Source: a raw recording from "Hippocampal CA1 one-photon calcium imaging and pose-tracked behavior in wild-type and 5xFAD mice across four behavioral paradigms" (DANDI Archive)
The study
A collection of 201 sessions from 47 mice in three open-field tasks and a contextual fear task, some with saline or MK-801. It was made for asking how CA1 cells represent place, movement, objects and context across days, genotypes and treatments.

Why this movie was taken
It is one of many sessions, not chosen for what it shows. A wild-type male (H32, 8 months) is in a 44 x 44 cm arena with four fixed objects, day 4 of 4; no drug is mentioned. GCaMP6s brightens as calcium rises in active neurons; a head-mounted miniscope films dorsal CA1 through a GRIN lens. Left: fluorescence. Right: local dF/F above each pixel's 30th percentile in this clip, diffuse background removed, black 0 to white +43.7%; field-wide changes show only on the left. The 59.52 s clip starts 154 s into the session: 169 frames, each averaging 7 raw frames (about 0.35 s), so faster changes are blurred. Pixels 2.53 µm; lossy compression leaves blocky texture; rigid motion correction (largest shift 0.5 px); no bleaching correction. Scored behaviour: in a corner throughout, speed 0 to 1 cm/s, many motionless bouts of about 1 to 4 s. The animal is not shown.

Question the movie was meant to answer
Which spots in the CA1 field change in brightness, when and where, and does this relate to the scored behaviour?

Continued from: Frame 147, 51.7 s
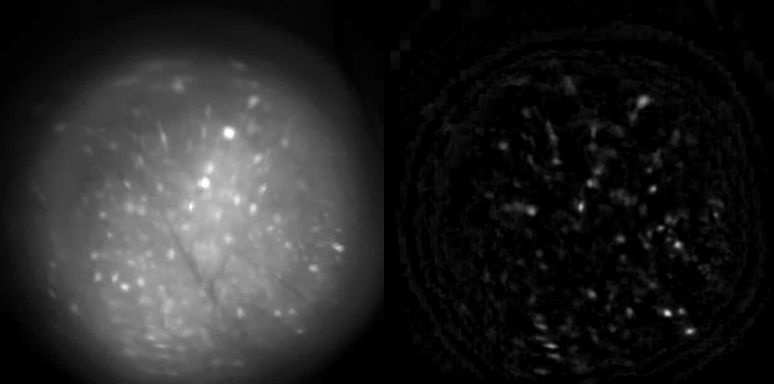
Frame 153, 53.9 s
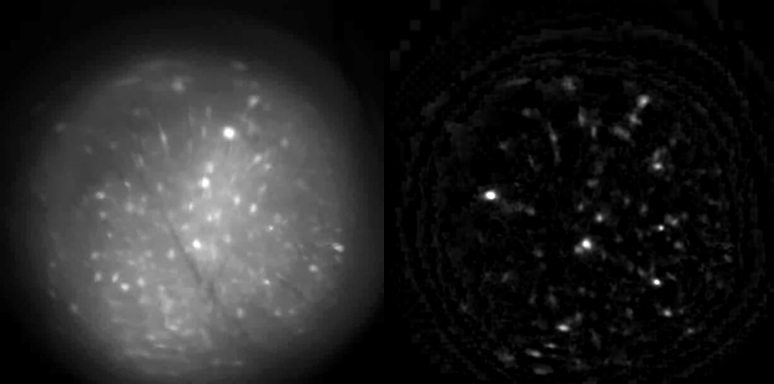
CA1 shifts from scattered weak activity to strong firing in a few neurons as the mouse comes to rest at 53.3 s. The raw haze reaches its highest point of the clip so far at about 52.1 s, near the end of the movement, then falls. By 52.4 s a lower-rim neuron and a cell below the steadily bright one come on, and another beside the steadily bright cell joins by 52.8 s. The last two then dim, while the lower-rim neuron stays raised. A small neuron across the vessel junction strengthens from 53.1 to 53.5 s and persists.

The two strongest bursts come last, within a frame of each other and of the stop. A neuron across the main vessel, toward the rim, goes from faint at 53.1 s to saturated at 53.5 s. The cell beside the vessel that fired near 1.4, 15.9 and 25.2 s begins to rise at 53.5 s and saturates by 53.9 s. It adjoins a weak cell active since 52.4 s but is distinct from it, so close neighbours need not burst together. Their common start at the onset of stillness allows one shared input, perhaps a ripple, though none was recorded.

The vessel-end pair and the far-side group mostly fade, consistent with slowed firing. The haze dims as the bursts begin, so general brightening cannot explain them.

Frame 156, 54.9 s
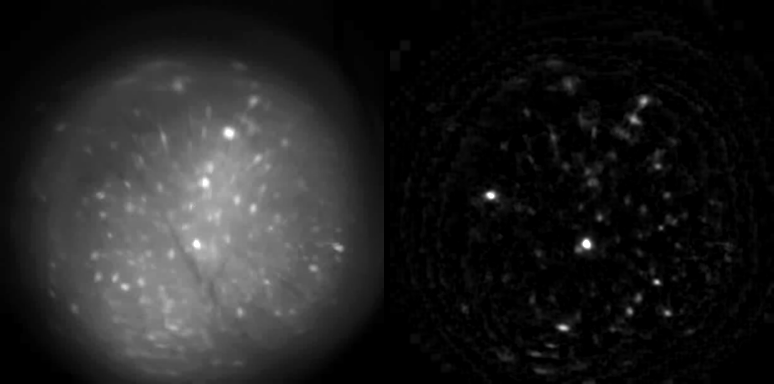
CA1 holds strong calcium in two neurons while most of the weaker ones lapse, with the mouse still in its corner. The mid-field cell beside the main vessel gains a little brightness after 53.9 s and stays saturated to 54.9 s, so its burst probably continued past the first averaged frame, with slow GCaMP6s binding adding to the rise. The neuron across the vessel is also still clipped, but its bright core is smaller by 54.9 s, which suggests its calcium has begun to fall.

The small neuron across the vessel junction dims over the same second, and the far-side cells fade, as expected after few spikes. By 54.6 s two weak neighbours near that junction neuron come on together, and a cell below the steadily bright one's rim-side neighbour strengthens. Shared input is possible but small in scale. The raw haze dims as they appear, so general brightening cannot explain them.

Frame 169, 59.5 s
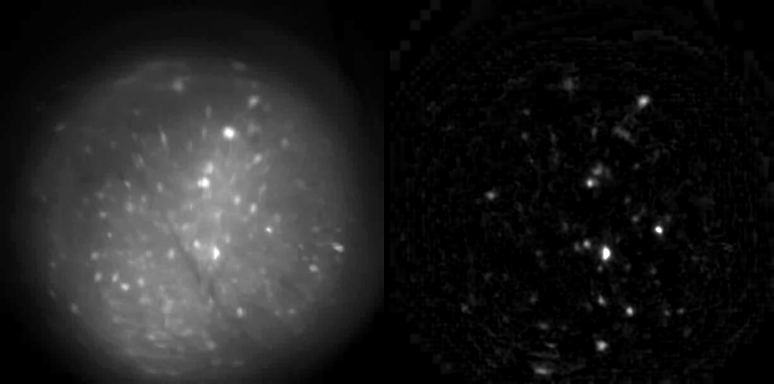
CA1 ends the clip with a few strongly firing neurons replacing others, as the mouse alternates between small movements (55.4 to 56.2 s and 57.4 to 58.8 s) and pauses. The raw haze rises at the start of each movement and falls in the pauses. The two cells saturated at 54.9 s decline over the next four seconds, consistent with slowed spiking and calcium clearance. At 56.3 s, about a second after the first movement began, the mid-field neuron at or beside the second-brightest raw spot, which fired near 42.5 s, fires strongly again. A neuron at the vessel's lower end and lower-rim cells come on with it, so shared input is plausible. Their later courses differ: the rim cell beyond the vessel end climbs over three frames to a peak near 57.0 s and fades after 58.1 s, suggesting added spikes.

At 58.8 s, as the mouse becomes still again, two more switch on: the cell just above the vessel junction that fired near 23 and 36.5 s, and one on the far side. Both brighten to 59.2 s as the haze dims, favouring cellular firing.

Place in the arena cannot explain this turnover, but small movements and stops accompany many of the onsets; ripples remain possible in the pauses.

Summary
CA1 neurons fire in spikes or bursts. Calcium enters, GCaMP6s brightens within a frame or two, then fades over seconds, halving in about 1.4 s in weak responses and 4 to 9 s in many of the strongest. Over about 60 s, with the mouse in one corner, a small, changing subset of neurons was active against a mostly quiet field. Two signals move together with behaviour. The diffuse haze from neuropil and deeper cells rises by 2 to 22% when the mouse leaves stillness and falls or stays flat while it is motionless. Individual neurons tend to switch on 0.3 to 1 s after movement begins, for example near 11.7, 23, 42.5 and 49.6 s. Others fire in or at the start of pauses, as at 13.5, 27.6, 30.8, 39.0 and 53.5 s. Cells that rose together often decayed differently, so shared drive was probably followed by cell-specific firing.

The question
The movie answers it largely. Compact spots, mostly single neurons, change in mid-field, beside the vessels and along the lower rim; the active set turns over within seconds and some cells recur. The brightest raw cell shows little change, though it nears the display ceiling. Behaviour is related. The haze began rising within about 0.6 s of the end of 13 of 15 motionless bouts (not after 20.3 or 34.4 s). Its frame-to-frame change correlated with scored movement (r = 0.64; no circular shift of the scoring matched it). Strong cell onsets ran at about 2.0 per second outside bouts and 1.6 within them, and followed movement most closely at lags of 0.35 to 0.7 s (r up to 0.39). Position and running cannot explain this, since the mouse stayed in the corner at 0 to 1 cm/s. Similar haze tracked speed in this mouse on day 1 (r = 0.69) and in another mouse (r = 0.51). Steady vessel contrast and shifts under 0.15 px argue against focus or image shift as the main cause; blood volume and unseen head movement remain possible.

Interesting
1. CA1 as a whole seems to brighten when the mouse stirs, even without walking. In head-fixed mice, small movements during immobility raise theta, lower ripple rate and engage a subset of place cells [PMC13400744]; the same arousal-linked input could act here. The timing is fairly certain, the cause is not. Record field potential and head acceleration with a calcium-independent reference signal.

2. Strong firing at the start of or within pauses (30.8, 39.0, 53.5 s), as the haze dims, could include sharp-wave ripples. Confidence is low without electrical recording. Test whether these cells are co-active again in later pauses, against time-shuffled data.

3. A few neurons recur: the one above the vessel junction (23, 36.5, 58.8 s) and the one beside the vessel (1.4, 15.9, 25.2, 53.5 s) return to the same spot within about one pixel, so each is very probably one cell. They may be unusually excitable or prefer this corner. By contrast, one far-side spot was two neighbours about 8 µm apart, firing in turn near 46 and 47.5 s. Compare their activity in other places and days.

4. The rim cell rose again at about 3 s, peaked near 5 s and then decayed for half a minute from about 9 s, its fall hidden at first by the clipped scale. A large calcium load, tapering firing, indicator buffering or an unhealthy cell could explain this; the CAG promoter is not neuron-specific, so a glial cell is also possible. Identify its cell type.

